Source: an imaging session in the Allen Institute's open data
# Same picture, different cells: eye position switches some neurons on and off in mouse visual cortex

A mouse watches one photograph flash on and off. One neuron in its visual cortex answers every flash, while another stays silent. Then the eye makes a small sideways jump, and the two trade roles. Three seconds later the eye jumps back, and they trade again. The picture is the same throughout.

In this recording from the upper layers of primary visual cortex (V1), part of what looks like unreliable firing is an orderly response to where the eye is pointing. Eye position sways most of the picture-driven cells and switches about a quarter of them on and off. A second surprise unfolds more slowly. Over the hour, about a third of the picture-driven cells lose most of their response, while others beside them carry on.

## The circuit and the experiment

Excitatory neurons in layer 2/3 of V1 receive visual input largely through layer 4, combine it with local inhibition and signals about the animal's state, and send the result to higher visual areas. Each cell is driven from a small region of the retina, its receptive field.

The Allen Institute imaged 90 such cells, 175 µm deep, in a four-month-old male mouse. The cells made the calcium indicator GCaMP6f, which brightens when they fire. The mouse had been trained to lick for water when a flashed picture changed. This session was a passive replay without reward. The eight natural pictures were fairly new to it, having appeared in only two earlier sessions.

Each flash lasted 250 ms and was followed by 500 ms of grey. A picture typically repeated 12 times before another replaced it. The hour held 4,616 flashes, 354 changes and 182 omitted flashes. Five minutes of grey screen came before and after, and ten showings of a 30-second film ended the session. The mouse was head-fixed on a disc and ran during 55% of flashes.

A response here is the brightening (ΔF/F) 0.1 to 0.5 s after flash onset. It excludes, as far as possible, the tail of the previous response, stray light from the screen and the glow of the surrounding axons and dendrites, called neuropil. A cell counts as active on a flash when its response exceeds 10%. Measurements come from this one session unless another study is named.

## 1. A flash activates about two cells in ninety

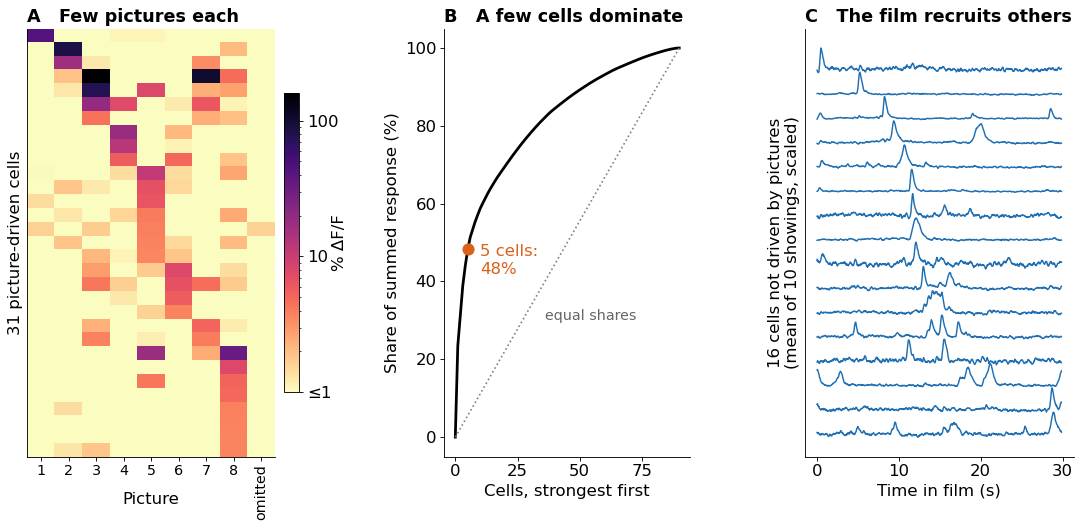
Thirty-one cells (34%) were picture-driven, meaning that their mean response to their best picture exceeded 3% and beat chance. The count depends on that bar: 42 cells exceeded 2%, and ten exceeded 10%. Twenty of the 31 reached half their maximum for just one picture (panel A), and 29 kept the same favourite in independent halves of the trials. The median cell rose halfway to its peak in about 140 ms. Five did so only at 280 to 340 ms, and probably signal the picture's disappearance.

An average flash activated 2.2 cells, against 0.4 when the flash was omitted. Five cells supplied 48% of the summed response, and one alone supplied 23% (panel B), although these are shares of brightening and not of spikes. Only six were active on more than half the flashes of their best picture. Even so, the population identified the picture on about 88% of held-out flashes (about 70% from inferred spikes alone), where guessing gives 12.5%. The top five cells alone reached 65%.

This much is expected. Yoshida and Ohki (2020, Nature Communications) found that a natural image drives 1.5 to 2.5% of mouse V1 neurons and can be decoded from a few strong responders. The likely cause is a high firing threshold, crossed only when a picture closely matches a cell's receptive field.

## 2. Eye position switches some cells on and off

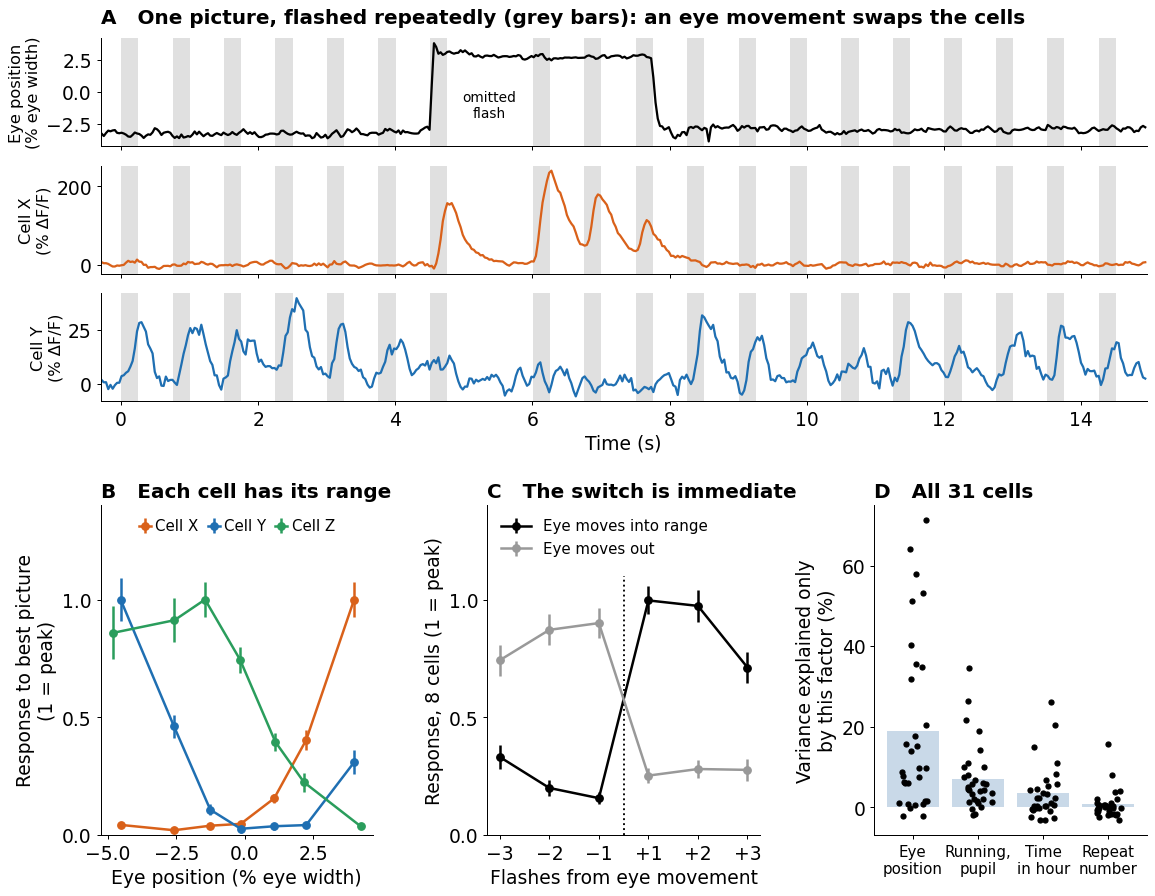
The eye made 569 rapid jumps, or saccades, during the hour, and held nearly still between them. That is 9.5 a minute, about three times the rate in the head-fixed mice of Miura and Scanziani (2022, Nature). The median jump moved the pupil sideways by 5% of the eye's width, which is very roughly 5 to 10 degrees.

These small shifts could have large effects (panels A and B). Cell X responded to its best picture with 92% ΔF/F when the eye lay to one side and 7% when it lay to the other. Another cell was active on 85% of flashes on its good side and on essentially none on the opposite side. In all, 26 of the 31 picture-driven cells depended on eye position after allowing for running, pupil size, time and brain movement.

Eye position uniquely predicted, on average, 19% of the variance in a cell's held-out responses to its best picture. Running and pupil size together uniquely predicted 7%, time in the hour 4% and repeat number 1% (panel D). The dependence was uneven, with a median of 10%. In eight cells, eye position alone predicted 28 to 68%, whereas the two strongest cells kept responding wherever the eye pointed. Averaged over all 31 cells and taken one at a time, eye position and running with pupil size were closer, at 15% and 13%, probably because running overlapped with time in the hour.

The switch took a single flash (panel C). When the eye moved into the favourable range of one of those eight cells, its response rose from 16% to 100% of its typical peak. When the eye moved out, the response fell from 90% to 25%. Five of the eight preferred one side and three the other, which a general surge of arousal would not produce. Each kept its preferred side whether the mouse ran or stood still.

The probable mechanism is simple: moving the eye slides a different piece of the picture into the receptive field. The alternative is a signal about eye position that scales all of a cell's activity up or down, and two observations argue against it. On a grey screen, the eight cells were nearly silent at either eye position. And one cell could favour opposite sides for different pictures. As the eye moved across, the strongest cell's response to one picture fell from 187% to 110%, while its response to another rose from 58% to 117%. Receptive fields were not mapped, so this explanation remains an inference.

The population coped better than its members. It identified the picture on 91% of flashes with the eye near centre and 84% with the eye far to one side. Given the picture, its activity also revealed where the eye was pointing (correlation 0.69 on held-out flashes). A higher visual area reading these cells would receive both facts mixed together.

## 3. Repetition cuts weak responses at once and strong ones slowly

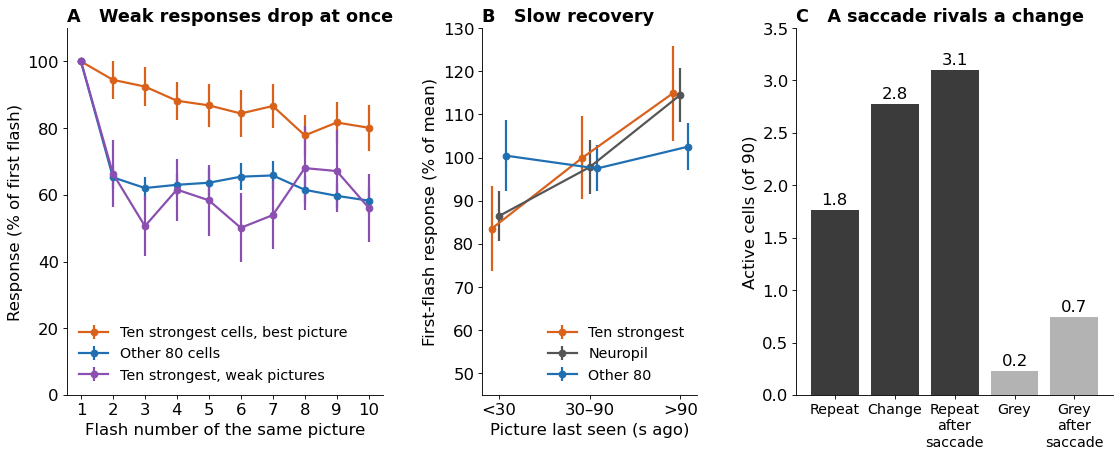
The first flash of a new picture activated 3.0 cells and the second 2.3. This loss was not shared equally (panel A).

The ten strongest cells, shown their best picture, kept 94% of their response on the second flash (95% confidence interval 84 to 106%). They slid to 80% by flashes eight to ten, about six seconds in. The other 80 cells dropped straight to 65% (59 to 72%) and then changed little, ending at 60%. The neuropil also fell in one step, to 69%.

These are probably not two kinds of neuron. When the ten strongest cells saw pictures that barely drove them, their small, noisy responses also dropped quickly, to 66% on the second flash. What matters seems to be how well the picture suits the cell. A change briefly recruits a fringe of marginal responses, and repetition strips the fringe away while sparing the core.

A plausible mechanism is depression of recently used synapses, acting on cells with a threshold. Losing part of the input silences a cell that barely fired but costs a well-driven cell little. Saturation of the indicator could also hide some of the decline in the largest responses.

A trace of each picture seemed to last much longer than its run of flashes (panel B). The strongest cells responded 38% more to a picture absent for over 90 s than to one seen within the last 30 s (p = 0.02 for the trend). The neuropil responded 32% more (p < 0.001). The other 80 cells showed no such effect, so the evidence for this slow memory is partial. No cell depended detectably on which picture came just before, although each pairing occurred only about six times. The neuropil did, perhaps through lingering signal.

An omitted flash acted mainly as a rest. No cell responded to omissions by as much as 3% on average. The ten strongest cells answered the next flash of their best picture 26% more strongly than the flash before the gap, but this recovery was not reliable across all 31 cells. In the same task, Garrett and colleagues (2020, eLife) found prominent omission signals in VIP inhibitory neurons, chiefly with familiar pictures. Those neurons were not labelled here.

## 4. A saccade recruits as many cells as a new picture

With the eye steady, a well-repeated picture activated 1.8 cells and a changed picture activated 2.8. A repeated picture that arrived just after a saccade activated 3.1 (panel C above).

Saccades often came with movement: about half of those made from rest began a run. But the pattern held when the mouse stayed still, with 1.2, 2.0 and 2.1 cells in the same three conditions. After allowing for running, pupil size and eye position, a change added 1.0 cell and a saccade 0.8, and the saccade's excess was gone two flashes later.

It is tempting to conclude that a saccade makes the old picture new by moving it onto rested synapses. The grey screen argues against that as the whole story. With no picture present, saccades still raised the number of active cells from 0.2 to 0.7. They also brightened the neuropil by 1.0%, compared with 1.6% for an average flash. Part of the extra activity therefore needs no picture. But the gain on grey was smaller, half a cell against 1.3, and came largely from different cells, so the shifted picture probably matters too.

Miura and Scanziani showed that V1 receives a non-visual saccade signal from the pulvinar nucleus of the thalamus, which persists when the retinas are silenced. That input is a good candidate for the response on grey, though the edges of the screen also move across the retina. Either way, a downstream circuit that merely counted active cells in this patch would confuse the mouse's own eye movements with changes in the world.

## 5. Running doubles the visual response

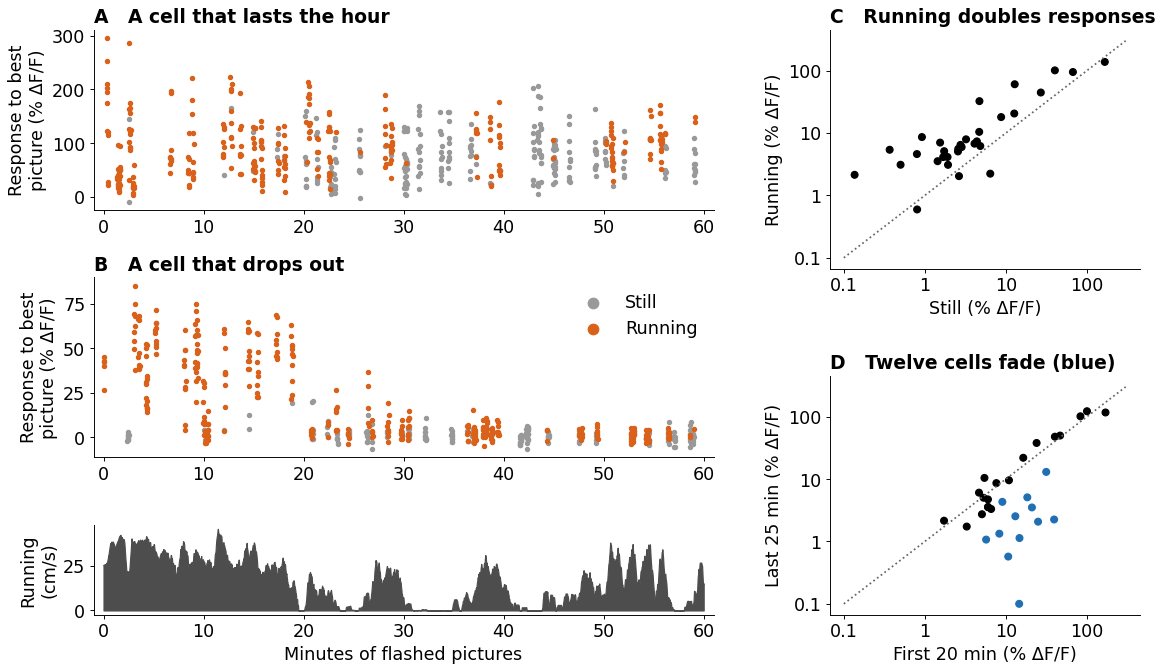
At matched eye position and time in the hour, 27 of the 31 picture-driven cells responded more during running, by a median factor of 2.2 (panel C). At the same stage of the hour, an average flash activated 2.3 cells during running and 1.3 at rest. The strongest cell was an exception, responding at 0.8 times its resting level.

Running seemed to amplify visual input without driving the cells by itself. During the final grey screen, about 0.5 cells were active whether or not the mouse ran. Pupil size, an index of arousal, mattered much less. A larger pupil in the stationary mouse went with responses only about 1.2 times as large, and not consistently across cells. Running still doubled responses at matched pupil size.

This gain is well known. A common explanation is that VIP neurons silence other inhibitory cells and so release the excitatory ones. Dipoppa and colleagues (2018, Neuron) found that account insufficient during visual stimulation, and their model also needed stronger feedforward input. This session cannot separate the two.

## 6. Over the hour, twelve cells lose most of their response

Between the first 20 minutes and the last 25, twelve of the 31 cells lost more than half their response, at matched running speed and eye position (panel D above). None doubled. Shuffling the order of trials produced only one or two such losses on average. The four cells that began strongest ended at 69 to 122% of their early level. Below them, a strong start gave no protection.

Some losses were nearly total. The cell in panel B began among the six strongest. With the mouse running fast and its eye near centre, it was active on 113 of 116 early flashes of its picture and on 1 of 79 late ones. Across the population, active cells per flash fell from 3.1 to 2.1, and the neuropil's rise at each flash shrank by about 30% at matched speed. The picture could be identified on 97% of flashes in the first ten minutes and on 83 to 89% in the second half hour, but about half of that decline went with the mouse running less.

Habituation is one candidate. Chaloner and Cooke (2022, Frontiers in Cellular Neuroscience) found that responses to a repeated grating in layer 4 of V1 decline over minutes, and that this requires NMDA receptors. One guess is that these still-new pictures were undergoing something similar.

Two rivals remain. First, the focal plane probably drifted: 15 of the 90 cells changed in resting brightness by more than 5% relative to their surroundings, and three of the fading cells dimmed by 9 to 13%. Drift is unlikely to explain everything, however. It was gradual, whereas the cell in panel B lost most of its response within a few minutes. Two fading cells gave larger signals in the closing film than in the first 20 minutes, so they were still visible and able to fire.

Second, the mouse ran almost continuously for about 19 minutes and only in bouts afterwards, and the cell in panel B fell quiet at that transition. Sustained running may be a brain state that later bouts do not reproduce, even at the same speed. The fading is clear, but it cannot be assigned to learning.

## 7. Many quiet cells are waiting for a different stimulus

Of the 59 cells that the pictures did not drive, 16 responded repeatably to particular moments of the film (first figure, panel C). Three of them fired at the same moment in all ten showings, although each had been active on fewer than 1% of flashes.

Responding to the pictures did not predict responding to the film. The film drove 23% of picture-driven cells and 27% of the rest, and only two of the ten strongest picture cells. The dominance of a few cells therefore seems to reflect their luck with these eight pictures more than a general excitability.

That leaves 43 cells, 48% of the total, with no sizeable, dependable response to either. All produced at least one large calcium transient, with a median of nine in 75 minutes. Even these rare events were often tied to the screen. During the flashes, about 60% of them peaked 0.15 to 0.45 s after an onset, a window covering 40% of the time, and among the 34 quietest cells 81% did. These cells probably receive visual input that seldom produces enough spikes to be seen.

## What this patch of cortex does

The findings fit one interpretation. Most layer 2/3 cells sit below threshold, and the picture and the eye's position together determine which few receive a well-matched input. Running, a change of picture or a saccade lifts a few more over the line, and repetition lets them fall back.

This is one field of view in one mouse, with no rewarded session for comparison. Calcium imaging of this kind misses most isolated spikes (Huang and colleagues, 2021, eLife), so a silent cell may still be firing a little. Cells that never fired would have gone uncounted, and a few of the outlines, including one of the five strongest, look like dendrites. Within those limits, a cell that answers only some flashes of its favourite picture need not be noisy. It may be reporting accurately on a retinal image that keeps moving.

